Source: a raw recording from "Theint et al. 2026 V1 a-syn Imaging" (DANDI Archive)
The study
Lewy body dementias involve alpha-synuclein aggregates in cortical neurons and impaired visual perception. The authors inject primary visual cortex (V1) of Thy1-jRGECO1a mice with alpha-synuclein pre-formed fibrils, which seed aggregates, or a control solution, and image the awake mice through a cranial window over the following months.

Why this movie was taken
It is one of many recordings of spontaneous or grating-viewing activity, collected to compare neuronal activity between groups. This awake, head-fixed mouse faces a black screen, 3 months after injection; which injection it got is not stated. The field is upper-layer V1. jRGECO1a, a red calcium indicator, brightens in neurons and their processes when they fire; aggregates are not reported. Left: fluorescence, fixed contrast. Right: same field, rise above each pixel's 30th percentile in the clip (dF/F, black 0% to white +90%); faint flickering grain is photon noise. Excerpt of 600 of 3000 raw frames (10 Hz), 4 averaged per frame: 150 frames, 0.4 s apart, 0 to 59.6 s. Pixels 1.1 µm. Frames were rigidly aligned and smoothed; motion in depth and bleaching are uncorrected. No stimulus events are given. The picture may be rotated or mirrored.

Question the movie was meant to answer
Which neurons or processes, if any, change brightness without patterned visual stimulation, when, and how often or together?

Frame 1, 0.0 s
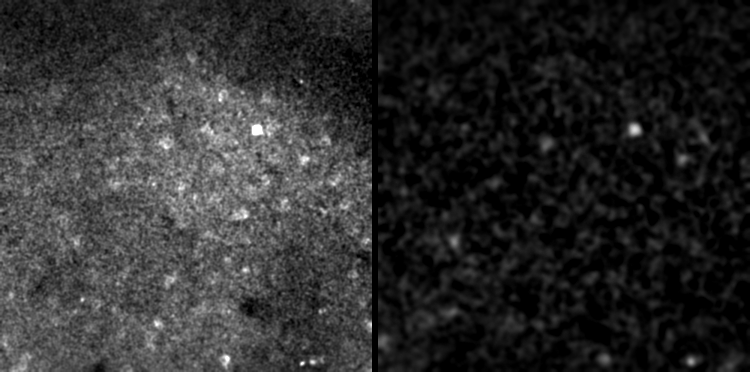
Upper-layer V1 is mostly quiet here, with one neuron strongly active and a few others weakly so. The tissue is a sheet of excitatory pyramidal neurons, which the Thy1 promoter mainly labels (PMC6181368), set in neuropil of dendrites, axons and synapses. When a neuron fires, voltage-gated channels admit calcium, jRGECO1a binds it and brightens within tens of milliseconds, then fades as calcium is pumped out. In V1 of Thy1-jRGECO1a lines the half-decay is only about 0.15 s (PMC6181368), so a short burst can come and go within one or two 0.4 s frames. Facing a black screen, these cells are probably driven by recurrent, thalamic and arousal-related inputs rather than by patterns. Alpha-synuclein aggregates could disturb synapses and excitability, but this mouse's injection is unknown and aggregates are invisible here.

One compact body, about the size of a soma, stands well above its own baseline and is also the brightest object in raw fluorescence, so it is probably firing. Fainter rises mark several scattered bodies, including one nearby and others toward the field's edges; a short oblique streak may be a dendrite, though it is close to noise. Many other bright bodies show little rise, so their brightness mostly reflects resting indicator. Dark gaps are probably vessels. Whether these cells fire together or repeatedly needs later frames.

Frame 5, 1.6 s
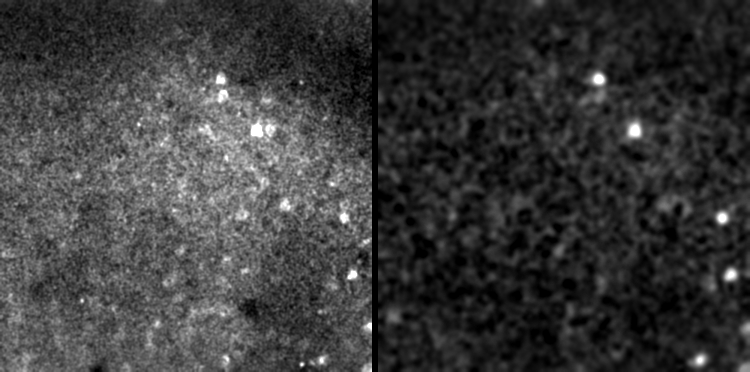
Activity has spread from one dominant neuron to a sparse group firing at nearly the same time. Around 0.4 s one cell far from the rest brightens briefly, an edge cell turns on, and two adjacent bodies begin to rise. By 0.8 s two more neurons on the same side as the edge cell join. Most then dim at 1.2 s, and at 1.6 s five separated cells rise strongly together, including the neuron active at the start. That cell had fallen close to baseline within 0.4 s, so this is a second transient; it stayed bright in raw fluorescence in between, so it also has a high baseline.

The dip and joint return suggest repeated bursts driven by shared recurrent or arousal-related input, though one coincidence could be chance. The neuropil brightens by about a tenth at 1.6 s. Neuropil in V1 does fluctuate coherently over wide areas (PMC5519560), so shared synaptic input fits, but the vessel-like gap and the dim margin brighten by the same fraction, so a field-wide change in detected light fits as well.

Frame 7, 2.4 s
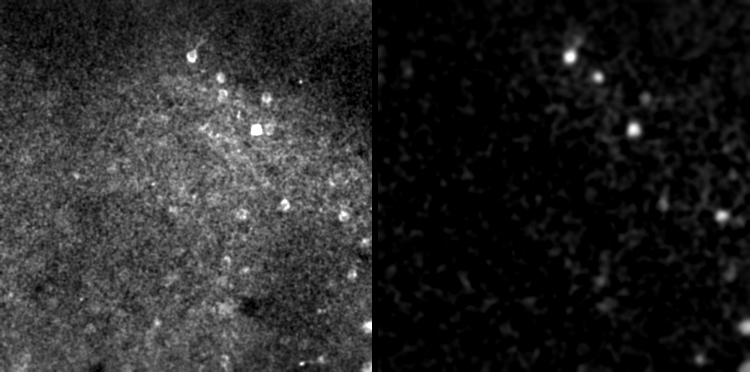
The joint burst is breaking up: the neurons rose together at 1.6 s but are falling at different times. The neuron near the bottom edge is back near baseline by 2.0 s and the lower of the two lateral cells is fading. The starting neuron holds near the display ceiling through 2.4 s, while the upper cell of the adjacent pair and the upper lateral cell hold until 2.0 s and then weaken. Because calcium clears within a few tenths of a second, such spread probably reflects longer or shorter bursts, with each extra spike admitting more calcium. A cell at the corner of the field brightens late, and the lower neighbour of the pair rises only weakly.

At 2.4 s another neuron lights up that had been too dim to notice. Its soma is pear-shaped and a tapering process leaves it, away from the other active cells, so this is probably a pyramidal cell seen with its dendrite as calcium enters both. The outlines of the quiet cells around it stay in place, so firing explains its appearance better than a change of focus. Neuropil signal falls meanwhile, so this cell rises against the general trend.

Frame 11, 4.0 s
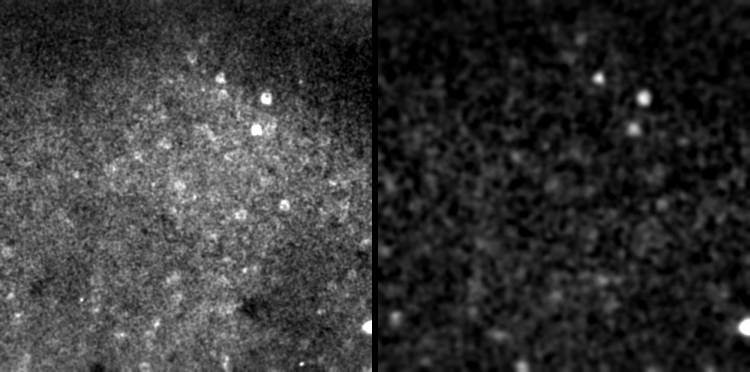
The network falls almost silent and then a partly overlapping group of neurons fires again. The newly visible neuron is at the display ceiling at 2.4 and 2.8 s while the starting neuron and most others sink toward baseline; it then halves by 3.2 s and is nearly gone by 3.6 s. A burst lasting until about 2.8 s, followed by calcium clearance, explains this course, and it is out of step with the neighbours.

A neighbour of the starting neuron rises alone at 3.2 s and dips. At 4.0 s it brightens again with the starting neuron, the upper cell of the adjacent pair and, most strongly, an edge cell, while weaker rises appear far from them. Shared recurrent or arousal-related input probably recruits them, but two joint events do not establish a rhythm. The field brightens by about a sixth between 3.6 and 4.0 s. Widespread synaptic input could do this, since calcium signals in these mice can change that fast, but the vessel-like gap brightens too, so part of the change need not come from neuropil calcium.

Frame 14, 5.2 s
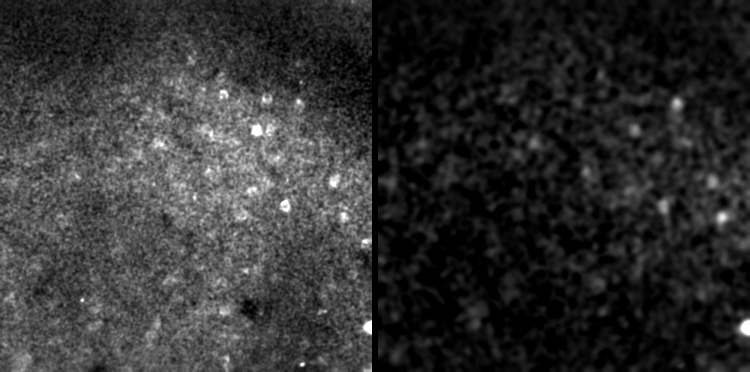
The second joint burst breaks up into staggered activity, with different neurons taking over in turn. The starting neuron and the upper cell of the adjacent pair are already fading at 4.4 s, while the starting neuron's neighbour peaks there and drops by 4.8 s. A more central neuron climbs from 4.4 s, peaks at 4.8 s and is weakening by 5.2 s; this rise and decay, offset from its neighbours, fits a burst of its own. A cell at the opposite edge is modestly raised from 4.0 to 4.8 s. The edge cell stays at the display ceiling throughout, probably because repeated spikes keep admitting calcium, though the ceiling hides any dips.

At 5.2 s the upper lateral cell fires strongly again. The lower lateral cell that joined it at 1.6 s stays at baseline; instead a different neuron above the upper one rises, together with a soma beyond the starting neuron's neighbour. So a new subset is recruited around one recurring member. In the adjacent pair the upper cell falls quiet while the lower keeps its usual ring outline, indicator kept out of the nucleus.

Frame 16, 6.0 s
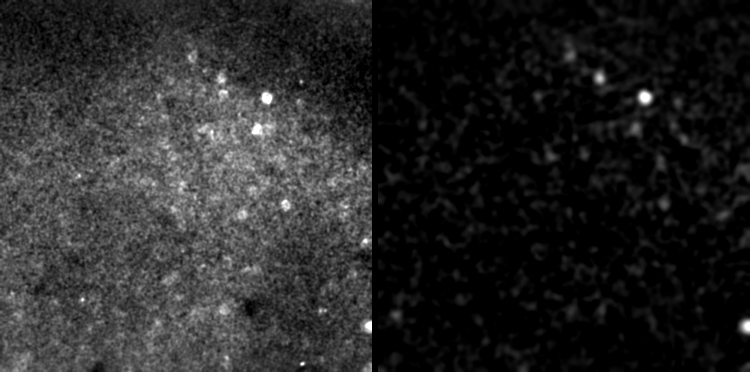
Activity narrows to a small neighbouring group while most of the local network quiets. The starting neuron's neighbour, which last peaked at 4.4 s, fires again: it rises by 5.6 s and reaches the display ceiling at 6.0 s, so spikes are probably still admitting calcium faster than it is cleared. The upper cell of the adjacent pair returns with it, as at 4.0 s, and a soma farther along is weakly raised. This repeated pairing suggests common input or a synaptic link, but two coincidences prove neither. The starting neuron contributes little this time, so membership changes between events. The edge cell remains near the display ceiling.

The upper lateral cell and the neuron above it fade to near baseline over about 0.8 s, a little slower than clearance alone, so a few late spikes probably stretch the fall. The soma beyond the neighbour falls mostly within 0.4 s, which is ordinary for this indicator after a short burst. The field as a whole also dims, through reduced synaptic input or a general loss of detected light, and the neighbour's strong, progressive rise runs against that trend.

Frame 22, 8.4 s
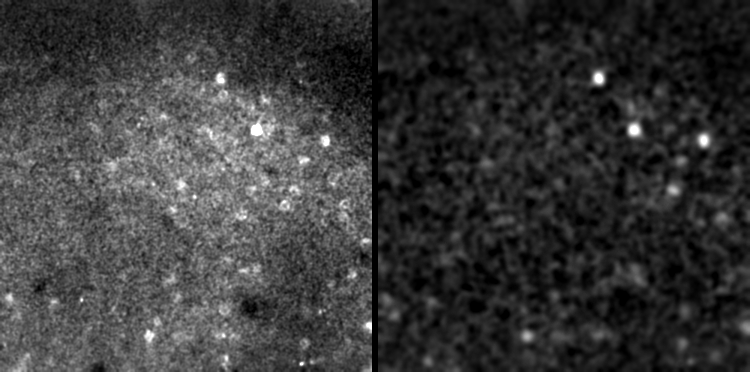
The local group quiets in turn, and after a second in which only a few cells fire, a different combination becomes active. The starting neuron's neighbour declines from 6.0 s to near baseline by 7.2 s; so long a fall probably includes dwindling spikes, since calcium itself clears faster. The upper cell of the adjacent pair dips at 6.4 s, rebounds at 6.8 s and then fades, as separate short bursts would. Between 7.2 and 8.0 s the upper lateral cell and the central neuron that peaked at 4.8 s rise again.

At 8.4 s the pair's upper cell, the starting neuron and a more lateral soma rise abruptly together, with weaker rises in at least three other somata, while the neighbour stays quiet. This weakens the pairing I suggested at 6.0 s and favours shared input recruiting variable subsets. The edge cell follows its own timing, falling by 6.8 s, reaching the ceiling again at 7.6–8.0 s and fading as the others rise.

The field brightens by about a tenth at 8.4 s, as expected from synaptic input, though the dim margin brightens as much. Cell outlines elsewhere keep their places, so the three strong rises are probably firing.

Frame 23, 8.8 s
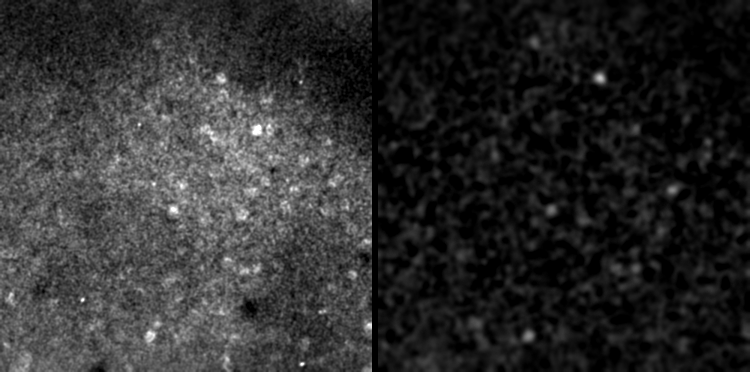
The joint activation ends within one 0.4 s frame, as brief bursts should in these mice. With a half-decay near 0.15 s in V1 of Thy1-jRGECO1a lines (PMC6181368), calcium clearance alone can return a neuron from a strong rise to near baseline by the next frame. The lateral soma does exactly that, dropping from the display ceiling to almost nothing, and the starting neuron also returns nearly to baseline while staying bright in raw signal. Both therefore probably fired a short burst around 8.4 s and then stopped. The surrounding cells keep their outlines and positions across the two frames, which argues against tissue movement as the main cause.

The upper cell of the adjacent pair declines only partway, so it probably kept spiking a little longer. A soma below the lateral one and a cell toward the bottom edge likewise keep modest rises. The event thus looks like shared recruitment with different burst lengths. One more central neuron brightens weakly. The whole field dims, which fits waning synaptic input or a general loss of detected light.

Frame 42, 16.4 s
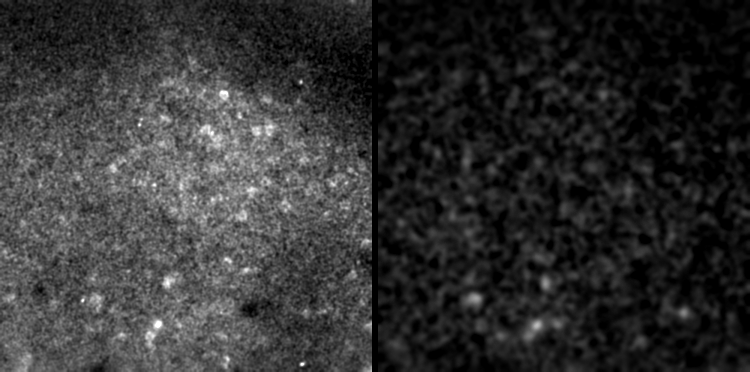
Firing moves through different small sets of neurons, with quieter gaps between. At 10.0 s a lower-central soma reaches the display ceiling and holds it through 10.8 s, so it probably fires a sustained burst. A soma just above it and cells near the bottom edge accompany it weakly, and by 10.8 s two more somata on its lateral side are strongly raised, making this the broadest event of the interval. By 11.2 s most have fallen to a third or half, while other cells rise, including one at the lateral edge. At 12.8 s somata and neuropil are briefly low together, and a few scattered cells rise at 13.6 and 15.2 s. At 16.4 s a modest cluster brightens near the bottom edge, its members mostly different from those at 10.0 s. One member had been building since 15.6 s, as repeated spiking would.

The upper cell of the adjacent pair has gone dim while the lower one stays distinct. Since the cells around it look unchanged, it has probably stopped firing rather than left the focal plane. The starting neuron's raw signal has dropped to about its touching neighbour's level, so its earlier persistent brightness was not simply fixed resting fluorescence; sustained firing probably contributed.

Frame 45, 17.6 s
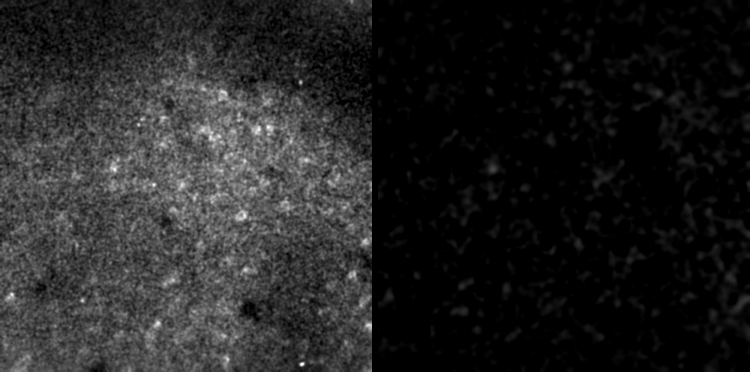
The local network sinks into a brief quiet spell, with no soma clearly raised at 17.2 or 17.6 s. The brightest soma of the cluster near the bottom edge fades from 16.4 s through 16.8 s and is at baseline by 17.2 s, a pace that fits a small burst with a few trailing spikes. Its companions vanish within the first 0.4 s, as expected if their spikes stopped sooner, because calcium in these cells clears in a few tenths of a second. One soma far from them, a ring with indicator kept out of its nucleus, brightens at 16.8 s only, which fits a single short burst.

The field then dims over two frames, about as low as in some earlier dips but not as low as at 3.6 s. Fewer active inputs would do this, probably through a dip in recurrent or arousal-related drive. But the vessel-like gap and the dim margin darken by a similar fraction, so the neuropil change cannot be separated from a field-wide change in detected light. No neuron shows a convincing new transient.

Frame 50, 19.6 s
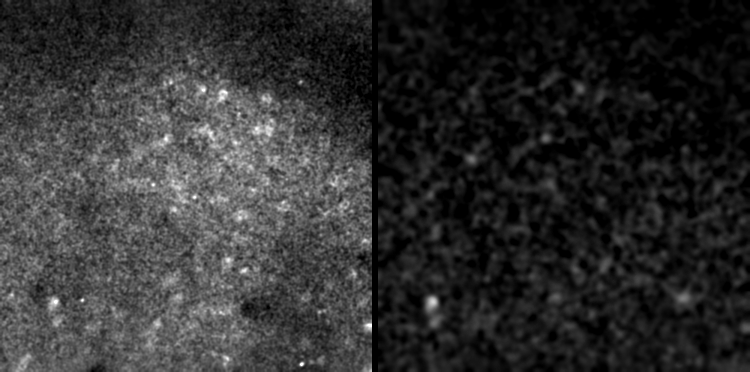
The local network stays mostly quiet, but two neighbouring neurons near the field's edge break the lull one after the other. The first rises clearly at 19.2 s and is already weaker at 19.6 s, when the adjoining soma, about 20 µm away, becomes the strongest signal in the field. Nearby bright specks hold their positions, so one cell sliding sideways is unlikely. The two probably fired brief bursts in sequence, through shared input or perhaps a synaptic link, but one 0.4 s offset cannot show that one drove the other. The first cell's quick fall is ordinary for calcium clearance after a short burst in these mice.

Elsewhere, a few somata brighten weakly around 18.4 s and mostly fade by 18.8 s. The lower cell of the adjacent pair, still ring-shaped, is modestly raised through 19.6 s, possibly from low-rate firing. Field brightness recovers, dips and rises again by 19.6 s, as fluctuating synaptic drive could produce, though a general change in detected light would look the same. This is a sparse reactivation, not another clear joint burst.

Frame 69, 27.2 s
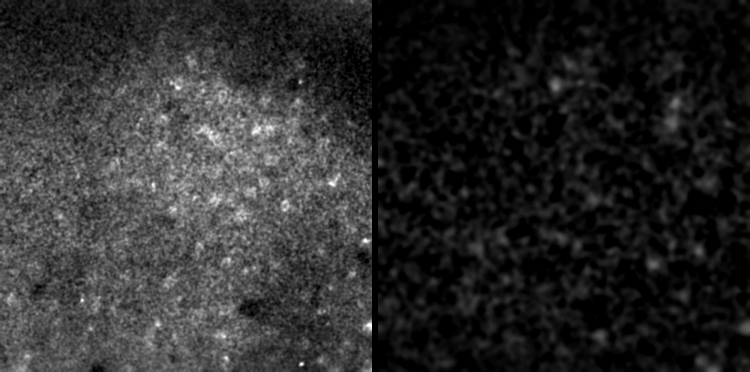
The network stays sparse, but single neurons and small sets fire short, sometimes strong bursts between quiet frames. The second edge neuron fades by 20.4 s and both are near baseline by 20.8 s. A soma on the bottom edge reaches the display ceiling at 21.6 s and has dropped by 22.0 s. The starting neuron rises modestly at 22.4–22.8 s with a lateral soma. At 24.0 s two central somata rise strongly together with weaker company, and both are down by the next frames, so calcium entered in one brief burst and cleared at once. The field is also brighter then, which fits shared recurrent or arousal-related drive, though it exaggerates weak rises.

At 26.0 s one lateral soma brightens clearly. At 26.8 s the soma beyond the starting neuron's neighbour, which last fired near 5–7 s, rises strongly with several separated cells; by 27.2 s only modest rises remain. This looks like loose turnover of small co-active sets rather than a sustained burst.

The starting neuron is brighter than its touching neighbour mainly while it fires at 22.4–22.8 s, and close to it in most other frames, so its raw brightness follows its activity.

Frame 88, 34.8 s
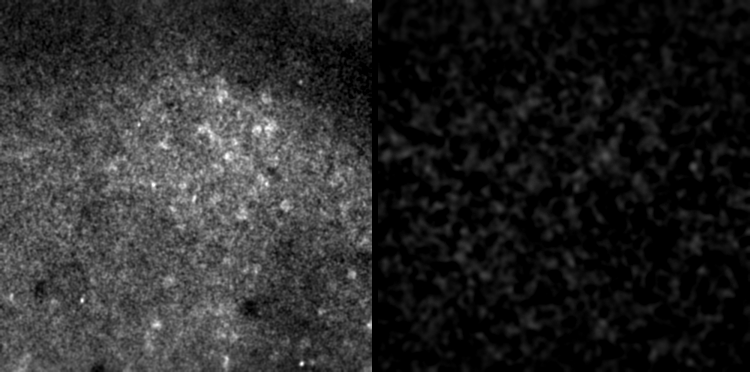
The network becomes active again, with firing passing between small sets of neurons before it sinks back into a lull. The starting neuron rises alone at 27.6 s. At 28.0 s a lateral soma, the one that rose at 26.0 s, fires strongly with a soma near the bottom edge and a more central one; it is at the display ceiling at 28.4 s and quiet by 28.8 s, compatible with clearance once spikes stop. At 29.2 s another soma near the bottom edge peaks with a central one, and the central cell persists to 29.6 s with a second lateral soma. That lateral soma drops and is raised again at 31.2 s alongside different scattered cells, so it probably fires twice.

Neuropil reaches single-frame lows at 30.4, 32.4 and 34.0 s, recovering within a frame or two, so these are flickers of drive or of detected light rather than long down periods. A soma near the bottom edge stands out through the 32.4 s low, and one far upper cell and the central neuron of 4.8 s fire at 32.8 and 33.2 s. By 34.8 s neuropil partly recovers with almost no somatic activity, so the two do not always rise together.

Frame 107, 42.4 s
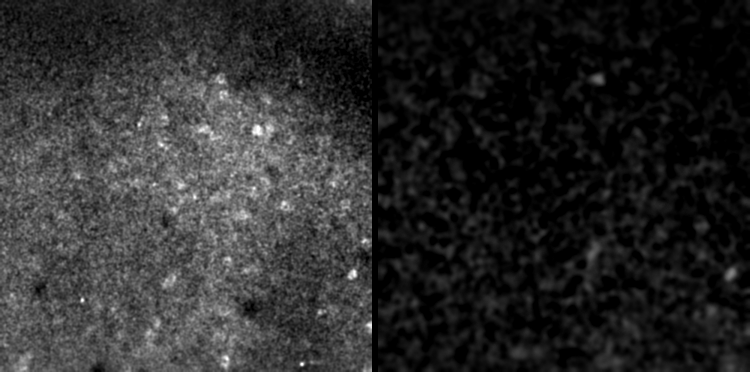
A separated set of neurons fires together, then activity thins into isolated transients, one of them very strong. A soma near the bottom edge starts at 35.6 s and reaches the display ceiling at 36.0 s, when at least four distant somata rise with it, while neuropil stays near its average. That pattern fits brief recruitment by shared recurrent or arousal-related input and shows that strong somatic firing needs no neuropil rise.

By 37.2 s only the upper member remains clearly raised, perhaps through a longer burst; it is quiet by 38.4 s. Another soma, at the bottom edge, is modestly raised from 36.8 to 38.0 s. One lateral edge neuron from the joint event keeps returning: it peaks at 36.0 and 37.6 s, is weakly raised at 38.4–38.8 s and fires its strongest burst at 42.0 s, at the display ceiling and almost alone, before falling by half at 42.4 s. It is the lower lateral cell of the 1.6 s event, now firing on its own schedule. A lower central soma also rises by itself at 39.6 s. Neuropil has single-frame lows at 39.2 and 41.2 s. At 42.4 s the upper cell of the adjacent pair brightens weakly.

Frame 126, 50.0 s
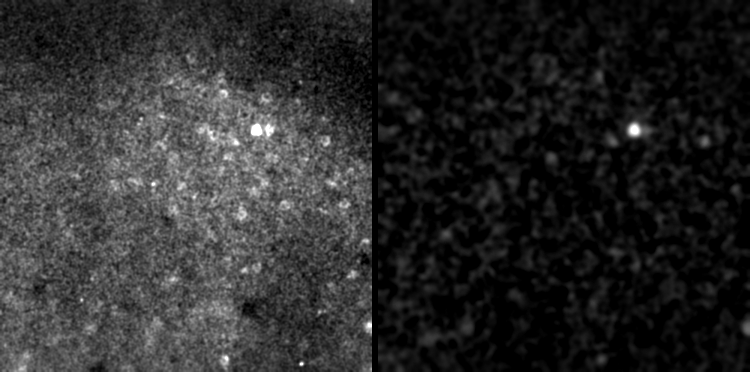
The starting neuron resumes strong firing and takes part in two joint events separated by sparser activity. At 43.6 s it rises to the display ceiling with the lower cell of the adjacent pair, a lower central soma and the lateral edge neuron, while the field brightens. At 44.0 s the neuron touching it fires too. At 44.4 s a lateral soma flashes to the ceiling for one frame with a soma at the bottom edge. By 44.8 s the starting neuron is still high with little company, probably through a longer burst or renewed spiking. By 46.4 s somata and neuropil are near baseline; a scattered set rises weakly at 46.8 s.

At 48.8 s neuropil rises again. The starting neuron and the same lower central soma return, now with different cells toward the bottom edge; at 50.0 s only the starting neuron remains strong. Shared recurrent or arousal-related drive probably recruits a partly fixed set.

The starting neuron falls to about its touching neighbour's raw level at 47.6 s, then outshines it from 48.4 s. Because the neighbour and the surrounding outlines stay steady, a focus change would not readily explain that difference, and renewed firing would.

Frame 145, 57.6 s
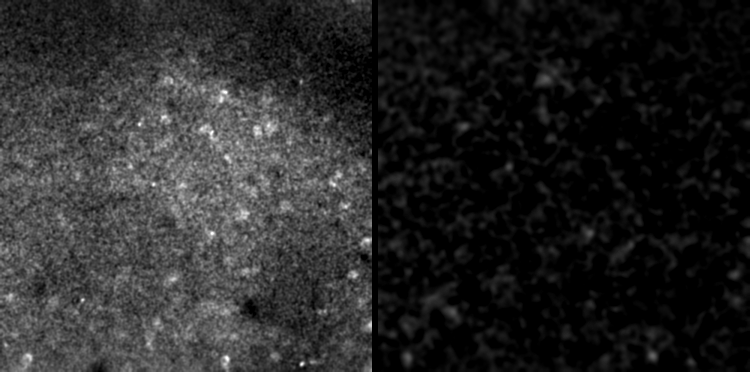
Firing passes quickly through small, changing sets of neurons, then the network sinks into another lull. The starting neuron fades by 50.8 s but is not finished: it fires again at 51.6 s, with the lower central soma that accompanied it at 48.8 s, and once more at 53.2 s, alone and while the rest of the field is dim. Their repeated pairing suggests common input or a connection. At 53.6–54.0 s a close neighbour takes over, reaching the display ceiling and fading through 54.4 s. At 54.8 s a soma near the bottom edge reaches the ceiling together with a distant upper soma and a second cell beside it; it is still leading at 55.2 s and is quiet by 56.0 s. The upper soma halves and rebounds at 56.4 s, so it fires twice. A lateral edge neuron rises at 56.0 s, and another lateral one at 56.4 s.

By 57.6 s somata and neuropil are low together, probably as recurrent or arousal-related drive wanes. The starting neuron's raw signal again drops to about its touching neighbour's level. Its baseline therefore probably includes sustained low-rate firing, which would hide small rises, although slightly altered soma outlines around 56 s mean focus may contribute.

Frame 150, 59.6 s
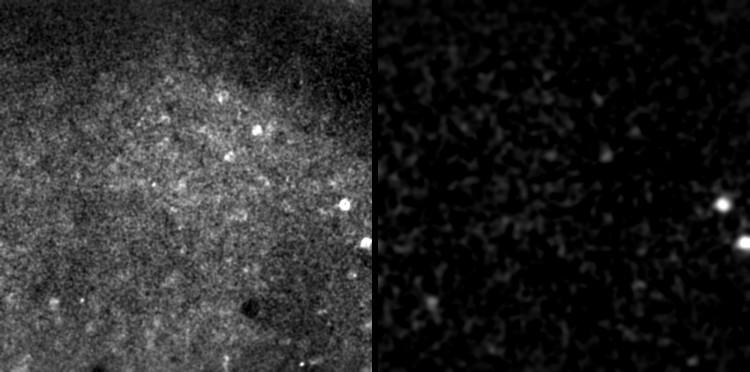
The network leaves its lull through a loose burst of scattered neurons, and the clip ends with two lateral neurons strongly active together. A lower lateral soma starts at 58.0 s, peaks at 58.4 s and is quiet by 59.2 s. At 58.8 s an edge neuron, a central soma and several dispersed cells are raised with it, a weak joint event. The edge neuron holds, then reaches the display ceiling at 59.6 s, probably through renewed spiking. Its close neighbour, roughly 45 µm away, jumps to the ceiling in that same frame. It was already a distinct ring at 59.2 s, so calcium entry explains its filling better than a focus shift.

Neuropil is slightly below average as these two peak, so strong somatic firing again needs no matching neuropil rise. Common input or a local connection could link them, but each has also fired strongly without the other, the neighbour at 44.4 s and the edge neuron at 56.0 s, so their firing is not tightly tied.

The starting neuron outshines its touching neighbour from 58.4 s with only a small rise above baseline, supporting a high baseline that hides modest firing. Across the minute, spontaneous activity is sparse and densest in the first ten seconds, with recurring cells in changing combinations and no clear rhythm.

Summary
Upper-layer V1 neurons fire sparsely here, probably driven by recurrent, thalamic and arousal-related input because the mouse sees only a black screen. Spikes admit calcium, which jRGECO1a reports as somatic brightening; in V1 of these mouse lines it halves in about 0.15 s (PMC6181368), so short bursts can vanish within one 0.4 s frame and longer rises imply continued spiking. Activity is densest in the first ten seconds. The starting neuron leads at 0 s, and separated neurons rise together at 1.6, 4.0 and 8.4 s, then fade at different times; an edge neuron stays near the ceiling from 4.0 to 6.0 s. A lower-central group fires at 10.0–10.8 s. Small, changing sets then alternate with lulls (17.6, 34.8 s), with strong bursts at 24.0, 28.0–28.4, 36.0 and 42.0 s. The starting neuron fires strongly at 43.6–44.8, 48.8–50.0, 51.6 and 53.2 s. Other cells peak at 54.0 and 54.8 s, and after a lull at 57.6 s two lateral neurons end the clip strongly active. Neuropil tends to be brighter when more somata are active, with clear exceptions.

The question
Without patterned stimulation, about 50 soma-sized sites rise at least once by more than half of baseline, on average fewer than two times each. Typically none or one or two are clearly raised at once, at most about nine. Active cells coincide more often than shuffled timing predicts, so some input is shared, but joint events are irregular and membership overlaps but changes. The firmest transients are the starting neuron (0, 1.6–2.4, 43.6, 50.0, 51.6, 53.2 s), its neighbour (4.4, 6.0 s), the edge neuron (4.0–6.0, 7.6–8.0 s), the lower-central soma (10.0–10.8 s), one near the bottom edge (36.0 s), the lower lateral neuron (1.6, 42.0 s) and the final pair (59.6 s). Processes are mostly unresolved, apart from one probable dendrite at 2.4–2.8 s. No clear jump of the focal plane shows in the quiet cells, but small depth movements cannot be excluded, and photon noise makes weak rises and exact counts uncertain. One minute cannot establish rates, rhythm or any effect of alpha-synuclein, since the injection is unknown.

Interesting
1. The starting neuron's raw fluorescence moves between its touching neighbour's level (16.4, 34.8 s) and well above it (0, 6.0, 59.6 s), sometimes with little rise above baseline. It may switch between quiet and sustained firing, with the high baseline hiding modest activity. Confidence is moderate, because the display clips its brightest frames and focus was not measured directly. Test with a calcium-insensitive second label and cell-attached recording.

2. Somatic firing and neuropil signal are only partly coupled: more somata are active when the field is brighter (correlation about 0.5), yet neuropil is average or low at 36.0 and 59.6 s despite strong firing. Local output and incoming activity may be partly independent. Confidence is low, because vessel-like gaps and the dim margin often brighten with the neuropil. Test with volumetric imaging, axonal indicators, a calcium-insensitive reference, and pupil and running records.

3. Neighbouring neurons fire in turn (19.2–19.6 s) or together (59.6 s, where the two signals remain separate). They may share input or be connected, but the final two also fired strongly apart (44.4, 56.0 s). Confidence is high that the final pair is active, but low for a link. Test with longer recordings, shuffled-time correlations and single-cell optogenetic stimulation.

